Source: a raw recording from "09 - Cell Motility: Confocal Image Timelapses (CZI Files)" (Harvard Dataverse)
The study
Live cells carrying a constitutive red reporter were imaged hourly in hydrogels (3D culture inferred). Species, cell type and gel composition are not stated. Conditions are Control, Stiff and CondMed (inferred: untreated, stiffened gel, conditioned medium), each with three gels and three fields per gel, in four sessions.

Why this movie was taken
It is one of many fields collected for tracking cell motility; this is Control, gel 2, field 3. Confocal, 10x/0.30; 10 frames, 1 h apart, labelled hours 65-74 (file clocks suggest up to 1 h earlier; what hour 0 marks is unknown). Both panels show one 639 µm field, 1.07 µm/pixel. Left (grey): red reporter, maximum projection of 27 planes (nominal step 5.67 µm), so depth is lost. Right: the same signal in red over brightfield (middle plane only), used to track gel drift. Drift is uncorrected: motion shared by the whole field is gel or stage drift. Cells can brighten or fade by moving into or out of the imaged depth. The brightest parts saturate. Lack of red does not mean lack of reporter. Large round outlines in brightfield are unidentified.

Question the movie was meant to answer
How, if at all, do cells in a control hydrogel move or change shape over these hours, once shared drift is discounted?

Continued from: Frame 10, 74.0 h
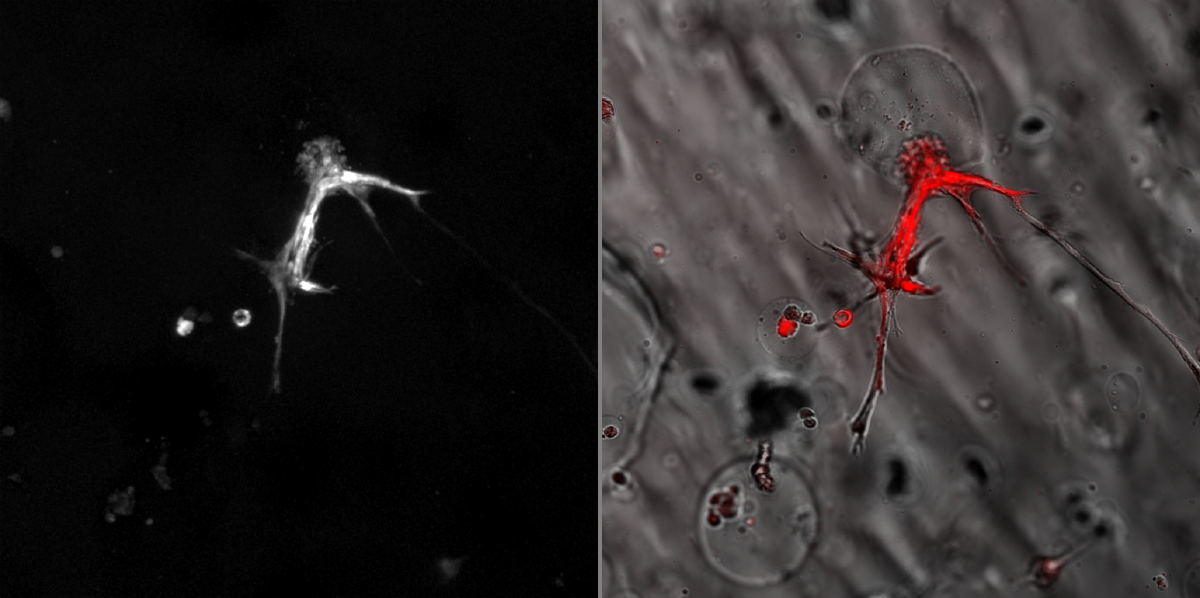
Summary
A mesenchymal-looking cell, or a few cells pressed together, keeps an anchored trunk and probes the gel with short-lived protrusions. In other 3D gels, actin extends such protrusions, integrins grip the matrix, and myosin pulls. None of these was labelled here.

The lower spike grew at 66–67 h, nearly paused at 68 h, shortened from 69 to 71 h, regrew at 72–73 h and lost its latest gain by 74 h. At the upper end, a spike already present at 65 h shortened at 66 h, was gone at 67 h, returned on the same line at 68–69 h and had gone again by 70 h. The middle upper arm gained a fine tip by 66 h, lost it at 71 h and regained it at 73–74 h. A flank process visible in brightfield throughout filled or came into view in the reporter at 71 h, then shortened at 74 h. A fine forked process appeared beside the descending arm in brightfield at 73 h and persisted. Meanwhile the outer half of the middle arm steadily lost reporter, and reporter advanced along the descending arm. The visible part of the long process kept its path; drift carried most of its fork out of the field at 68 h. The granular clump kept rearranging, while most compact bodies mainly drifted.

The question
The movie answers this largely for one cell. The trunk and its surroundings shift together by roughly 30 µm between 65 and 74 h, most of it in the 68 h step, and after alignment the trunk stays within about 1 µm, so the main cell shows no translocation. It does change shape: individual tips advance or withdraw by about 5–35 µm per hour. The clearest evidence is the lower spike at 66–67, 69 and 72–74 h, the upper spike at 65–70 h, and the middle upper arm at 71–74 h. One cell in each of two other control fields also stayed within about 4 µm of its start over the same hours. Fibroblasts in collagen likewise extend and retract protrusions on the spot, and this pulls on the matrix without locomotion [PMC2764386]; whether this cell pulls on its gel was not measured. The projection hides movement in depth, hourly frames miss faster cycles, and a few cells cannot represent the control condition.

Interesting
1. The cell reuses probing sites: the lower spike regrows from the same bright base, the upper spike along its earlier line, and the middle arm's tip to almost the same endpoint. Lasting adhesions or channels left in the gel could guide this. Reuse is fairly sure, its cause is not. Faster imaging with actin and adhesion markers and a labelled gel would test it.

2. Cell contents move although the trunk does not. Relative to the compact bodies, the outer half of the middle arm loses about four fifths of its reporter, nearly half of it in the first hour. In the descending arm, the reporter front advances about 4 µm per hour along a process that brightfield shows throughout. It kept advancing while the image dimmed to 70 h, so brightness alone cannot explain it. Cytoplasm is probably leaving one arm and entering another, perhaps before reinforcement or slow movement. The shift is fairly sure; its meaning is not, and a tilt in depth could contribute. The long process's brightening is not evidence, because the other objects brightened in the same hours. Longer imaging with a nuclear label, or photobleaching an arm, would test it.

3. The granular clump keeps changing its lobes where the trunk meets the round outline. It could be blebbing of the cell's own end, perhaps because that boundary supports it differently, or a dying neighbour. The remodelling is fairly sure, its ownership is not. Membrane and nuclear labels, annexin V and a myosin inhibitor would help separate these.

